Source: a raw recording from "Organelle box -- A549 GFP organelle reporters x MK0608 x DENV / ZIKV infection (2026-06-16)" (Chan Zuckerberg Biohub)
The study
Live human A549 lung adenocarcinoma cells, each well carrying one GFP organelle marker and one mCherry virus reporter, are imaged with or without dengue or Zika virus, and with MK-0608 (an inhibitor of viral genome replication) or its solvent DMSO.

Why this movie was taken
It is one field of the uninfected, DMSO-only control for the G3BP1/Zika set; the other wells add Zika virus, MK-0608 at 30 µM, or both. Top left: GFP-G3BP1, a stress granule marker (maximum projection that may not span the whole cell depth). Top right: label-free phase, one plane. Bottom left: mCherry pAL17, a ZIKV translocation sensor; from general knowledge, such sensors sit in the endoplasmic reticulum and enter the nucleus when the viral protease cuts them. Bottom right: merge, GFP green, mCherry magenta. Spinning-disk confocal, 0.353 µm per pixel. Only four frames, 0, 6, 12 and 18 h after the first, so cells can move, divide or detach unseen. Gamma 0.7, fixed contrast; bright parts may saturate. No bleaching, drift or focus correction. Fields of one well may overlap.

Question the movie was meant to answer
Without virus or antiviral, how are G3BP1 and the sensor distributed, and do they or the cells change over 18 h?

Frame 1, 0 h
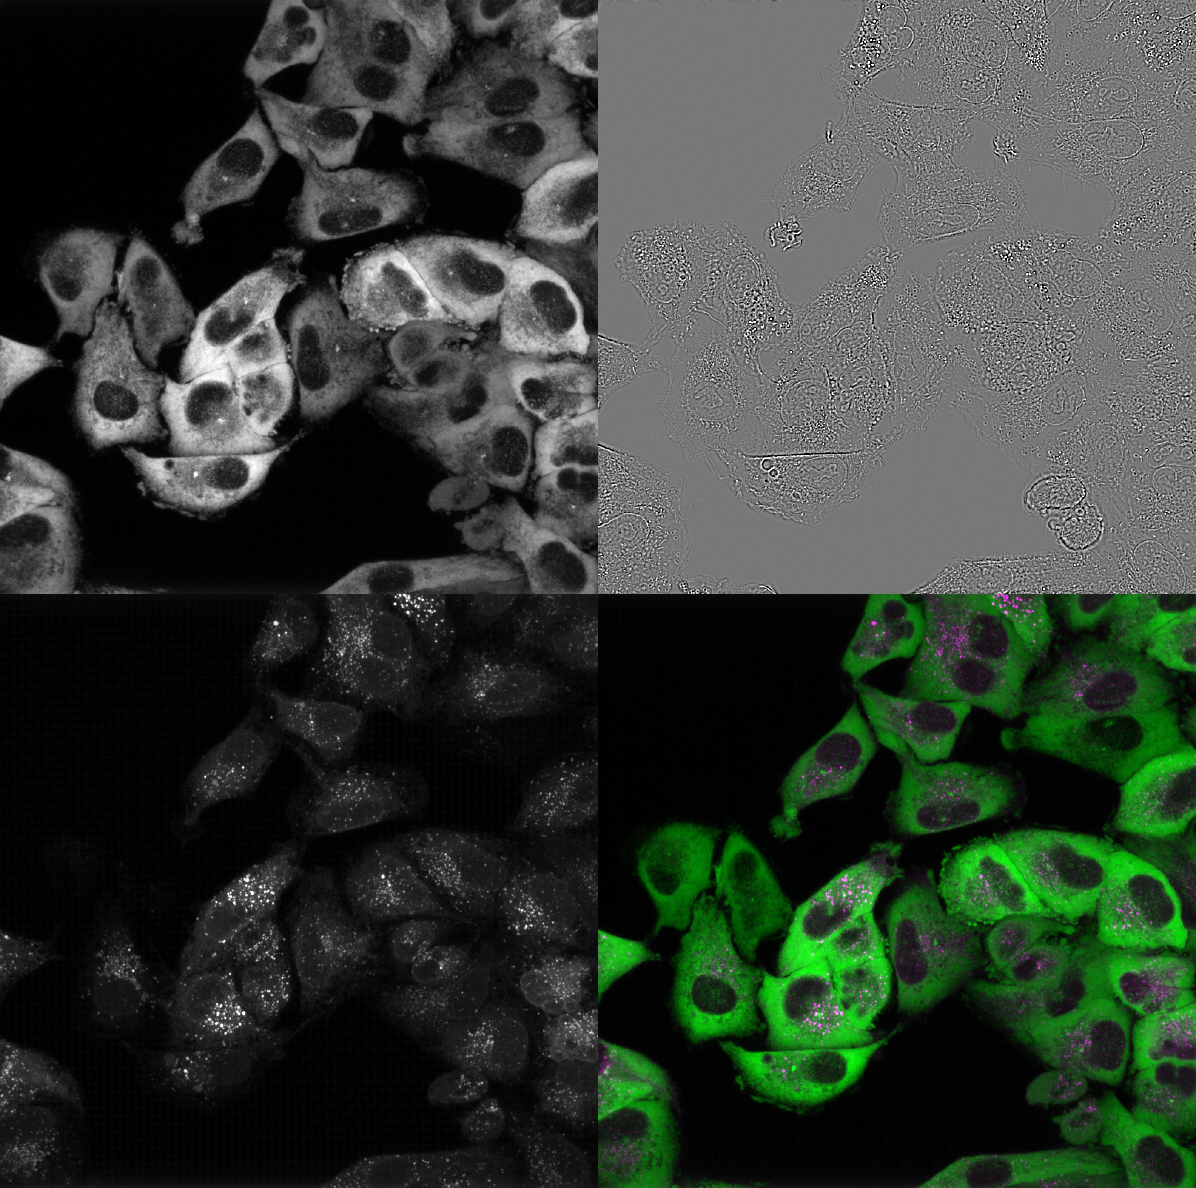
These A549 cells form a patchy epithelial sheet covering roughly 60% of the field, and most carry two reporters of what a flavivirus would do to them. G3BP1 is an RNA-binding protein that normally stays dispersed in the cytosol. When stress stalls translation, released mRNAs bind it and it condenses into stress granules, a response that Zika virus dampens under arsenite in other cell lines (PMC6613768, PMC5531678). The sensor should sit on the ER until the viral protease frees its mCherry to enter the nucleus, as a related sensor does in dengue infection (PMC9640912). With no virus and only DMSO, this field shows how both behave from culture alone.

The cells look largely unstressed. G3BP1 fills the cytoplasm and is mostly excluded from nuclei; only one or a few small bright foci appear in some cells, often near the nucleus, too sparse for a full stress-granule response. Its level differs between neighbours, probably through unequal reporter expression. Sensor mCherry is concentrated in perinuclear puncta, perhaps lysosomes accumulating acid-stable mCherry, or sensor aggregates. Between them lies a faint haze, and some nuclei have faint rims, suggesting a nuclear-envelope/ER pool. The nuclei are dim rather than empty, with a diffuse signal close to that haze. Two cells of the left-hand group show almost no sensor, so their nuclei could say nothing about protease.

Most cells are spread and touching neighbours, with open space to migrate or divide into. A rounded, refractile pair at the sheet's lower edge could be loosely attached, dying or recently divided; one frame cannot tell.

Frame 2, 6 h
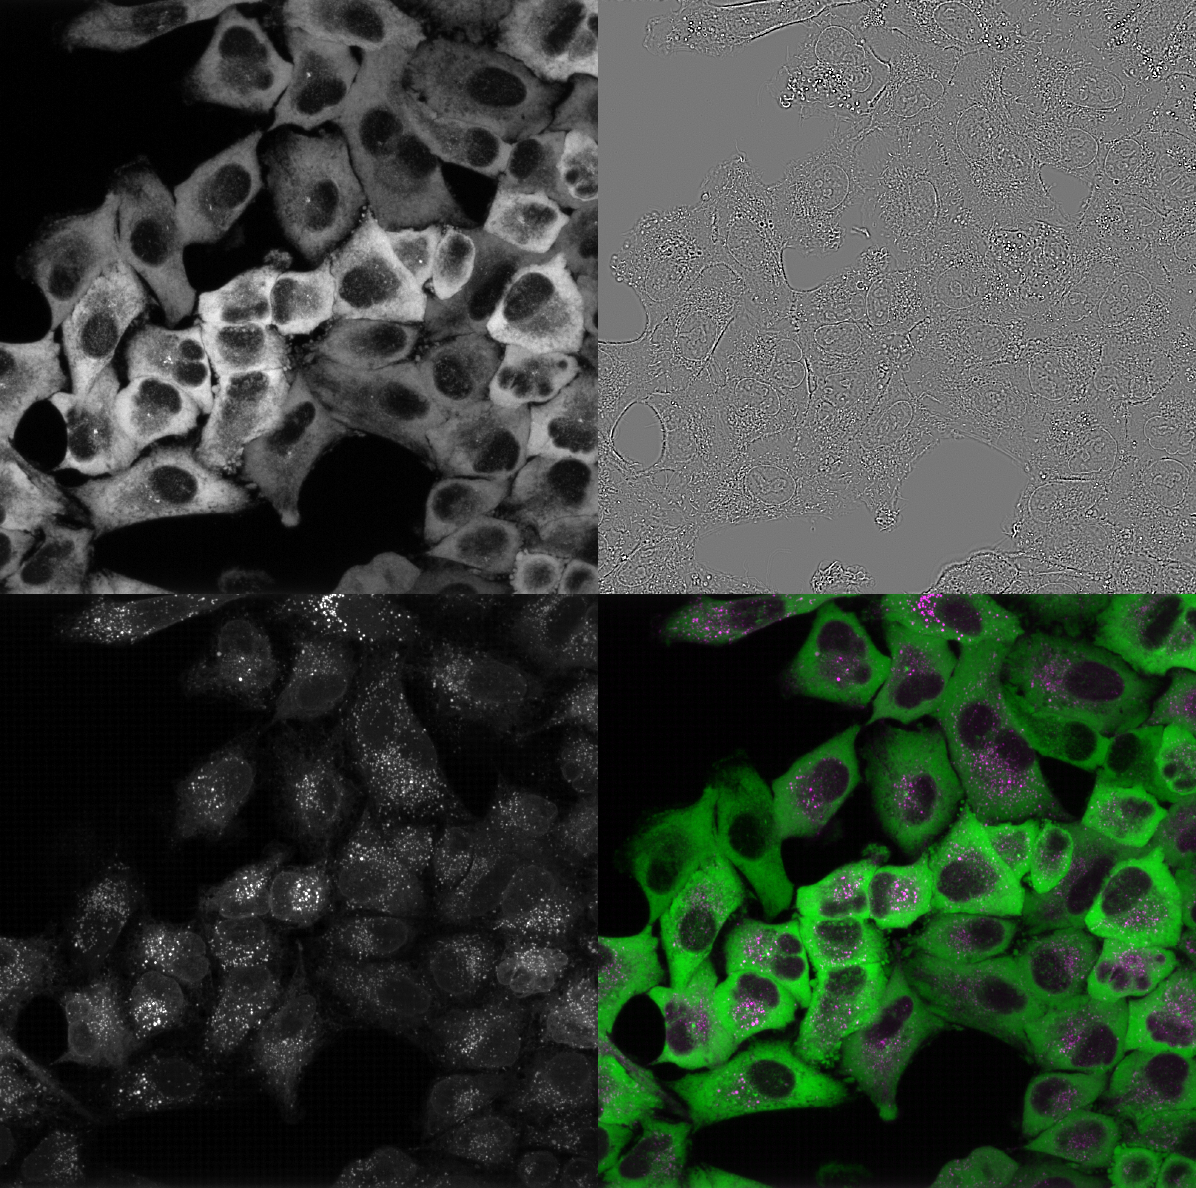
The sheet is closing its gaps, now covering about three-quarters of the field, as expected of healthy, uninfected A549 cells. The space between the upper cells and the central cluster has largely filled, and more, often smaller cells occupy the field, especially among those with high G3BP1. Division and migration probably both contribute, but no clear mitosis was caught and cells also entered from outside the view, so the increase is not a growth rate. A newly rounded, refractile body at the lower border has nearly uniform G3BP1 and no clear nucleus; it could be in or near division, but it is cut by the field edge.

The rounded pair at the lower edge has probably become the two flattened, low-G3BP1 cells now there. That favours recent division or re-attachment over death, if they are the same cells.

Several cells have two or lobed nuclei, including an upper binucleate cell that seems to persist from 0 h, so not every paired nucleus marks a fresh division.

G3BP1 remains dispersed in the cytoplasm with only sparse foci, so the closing of the sheet has triggered no general stress-granule response. Sensor mCherry stays in perinuclear puncta. The nuclei remain dim, at about the level of the surrounding haze and no higher than at 0 h, giving no sign of protease-like release.

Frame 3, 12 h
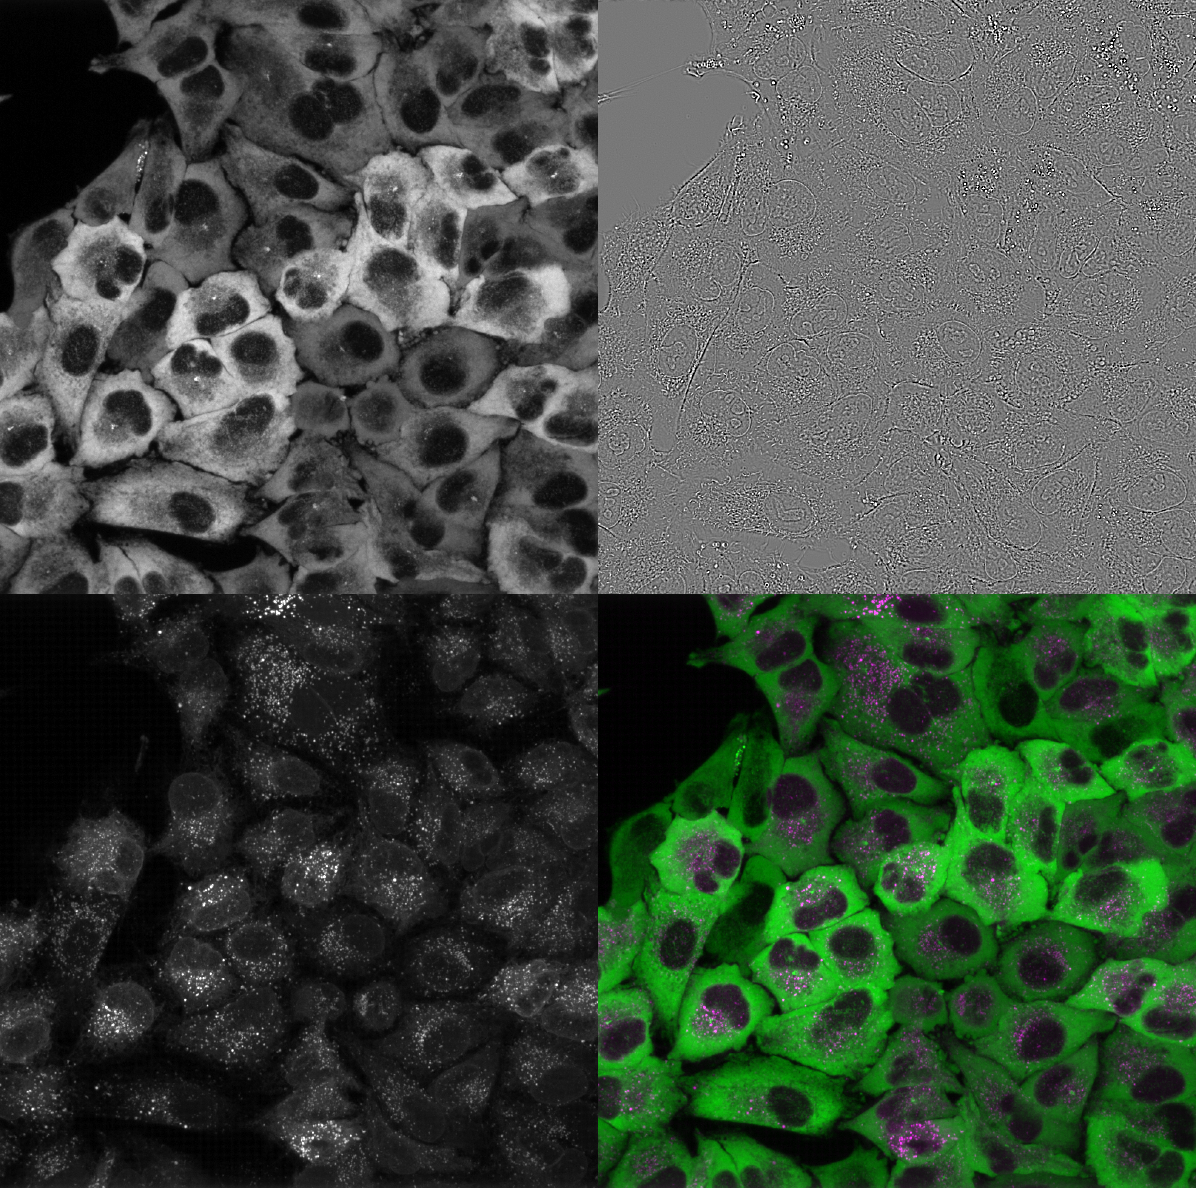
The uninfected sheet is approaching confluence, covering about nine-tenths of the field. Low-G3BP1 cells now occupy most of the large gap below the central cluster, leaving mainly the upper-left opening and a slit near the lower edge. Division and migration probably both contribute. Two small, matched low-G3BP1 neighbours with weakly outlined nuclei are probably recent daughters, although no mitosis was seen. The large upper cell keeps its two touching nuclei and has shifted with its surroundings, supporting stable binucleation.

G3BP1 stays dispersed, with the same sparse foci. Several foci lie in the hollow of a lobed nucleus, which might point to centrosomal or lysosomal material rather than stress granules. A row of puncta along one thin cell margin at the free edge is local, and a thin rod of sensor signal runs along it too. That fits membrane fragments or a retraction fibre better than stress granules.

The sensor stays mostly in perinuclear puncta, with faint rims around many nuclei that suggest a nuclear-envelope/ER pool. Nuclei stay at about the level of the surrounding haze and none fills brightly, so protease-like release is still not evident.

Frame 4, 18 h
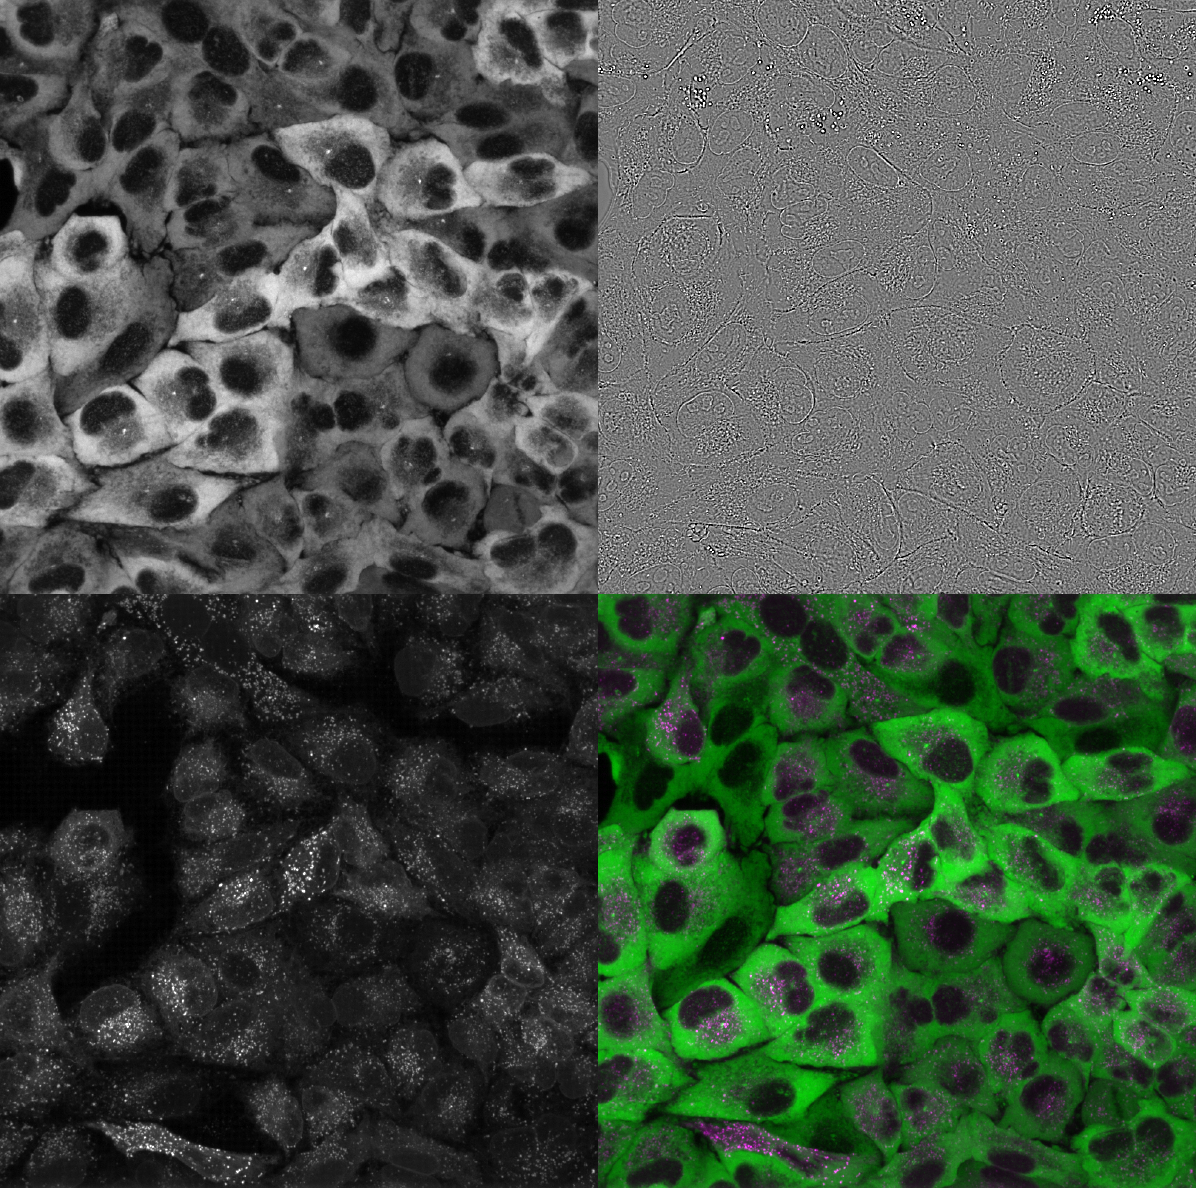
The uninfected cells have almost completed a confluent sheet and are still dividing. One low-G3BP1 cell near the lower right has lost its nuclear outline. G3BP1 is uniform across it except for a thin dark plate about 14 µm long, which also shows in phase, and the sensor is absent from the same band. This is probably a metaphase plate seen edge-on: chromosomes exclude both reporters after the nuclear envelope breaks down. So division contributes cells, while migration is probably a major part of the closing. Low-G3BP1 cells have spread across the upper-left opening, leaving a small gap at its edge, and the lower slit has largely filled. Packing is uneven: several high-G3BP1 cells near the center are now narrow and angular, as if squeezed, while the four-cell group below them has kept its arrangement.

Many of the cells that closed the opening show almost no sensor signal despite clear G3BP1, like the sensor-poor cells present on that side from the start. A dark nucleus in such a cell says nothing about protease activity.

G3BP1 remains dispersed with sparse foci, including those in the same lobed-nucleus cell of that group, so near-confluence has not triggered general granule assembly. The edge puncta are gone, fitting a local, transient structure. Where present, the sensor remains punctate, and its nuclear level has not risen relative to the surrounding haze. In one low-G3BP1 cell, puncta now overlie the nucleus but do not fill it diffusely, so they probably lie above or below it.

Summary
Uninfected A549 cells spread, migrate and divide until neighbours restrict their space. At 0 h they formed a patchy sheet over about 60% of the field; coverage reached about three-quarters at 6 h and nine-tenths at 12 h, when low-G3BP1 cells occupied most of the lower gap, and was nearly complete by 18 h. One probable metaphase cell at 18 h, with a chromosome plate and no nuclear outline, shows that cells were still dividing near confluence. Cells also crossed the field edges, so the shares of division and migration are unknown.

G3BP1 in other work condenses with mRNA into granules when translation stalls. Here it stayed cytoplasmic and largely outside nuclei in interphase cells at every time, with sparse foci that did not increase, so neither culture nor crowding triggered a general granule response. Its level differed persistently between cells, probably through unequal reporter expression.

The sensor, meant to release mCherry to the nucleus after viral protease cleavage, stayed mainly in perinuclear puncta, with faint nuclear rims in some cells. Nuclei were dim rather than empty, at about the level of the surrounding haze throughout. Some cells showed almost no sensor; the left-hand sheet already contained such cells at 0 h.

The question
Largely answered for this field. All four frames show dispersed G3BP1 with few foci, and a mainly punctate sensor without bright, diffuse nuclear filling. The median nucleus-to-haze sensor ratio went from 0.96 to 0.87, and bright G3BP1 foci from about 2 to 1 per 1000 µm² of cell. The clearest change is in the cells: gaps close progressively from 0 to 18 h.

These negatives mean something because both reporters can respond. In two Zika fields of one other well, measured the same way, the median sensor ratio rose from about 1.0 to 1.8-2.7 by 12 h, and bright G3BP1 foci rose five- to eightfold by 18 h. An uninfected MK-0608 field and a second field of this well stayed near the values here.

The movie cannot exclude short-lived granules between frames, weak nuclear sensor signal, or small intensity changes, since bleaching and focus were not corrected. Sensor-poor cells, plainest at 18 h, cannot report protease activity. One field cannot represent the well, and fields of one well are not independent replicates.

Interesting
1. Many nuclei are lobed, paired or apparently fragmented, conspicuously at 12 and 18 h. They could reflect failed cytokinesis, mitotic errors or crowding; some were present at 0 h, as they were in other fields with and without Zika, which suggests a property of these cells. I am confident of the shapes, but not of an increase or cause. Frequent imaging with a DNA and lamin label, in parental cells too, would test this.

2. Small G3BP1 foci recur beside nuclei, sometimes in the hollow of a lobed nucleus. They could be centrosome-associated, lysosomal (G3BP1 is reported at lysosomes when stress granules are absent, PMC8586448) or small stress granules. The foci rarely coincided with sensor puncta, about as often as nearby cytoplasm did, so the two are probably different structures. The location is moderately clear, the identity unknown. Staining for pericentrin, LAMP1, TIA1 and poly(A) RNA, with arsenite as a positive control and cycloheximide to dissolve true granules, would separate these.

3. The sensor is mainly punctate rather than reticular and varies greatly between cells. The puncta could be aggregates or lysosomal mCherry, which can be released from fusion proteins there (PMC3931630), and sensor-poor cells could have silenced or lost the construct. I am confident of the pattern, but not the cause. LysoTracker, an ER marker, full-length sensor blots and sorted clones would test this.

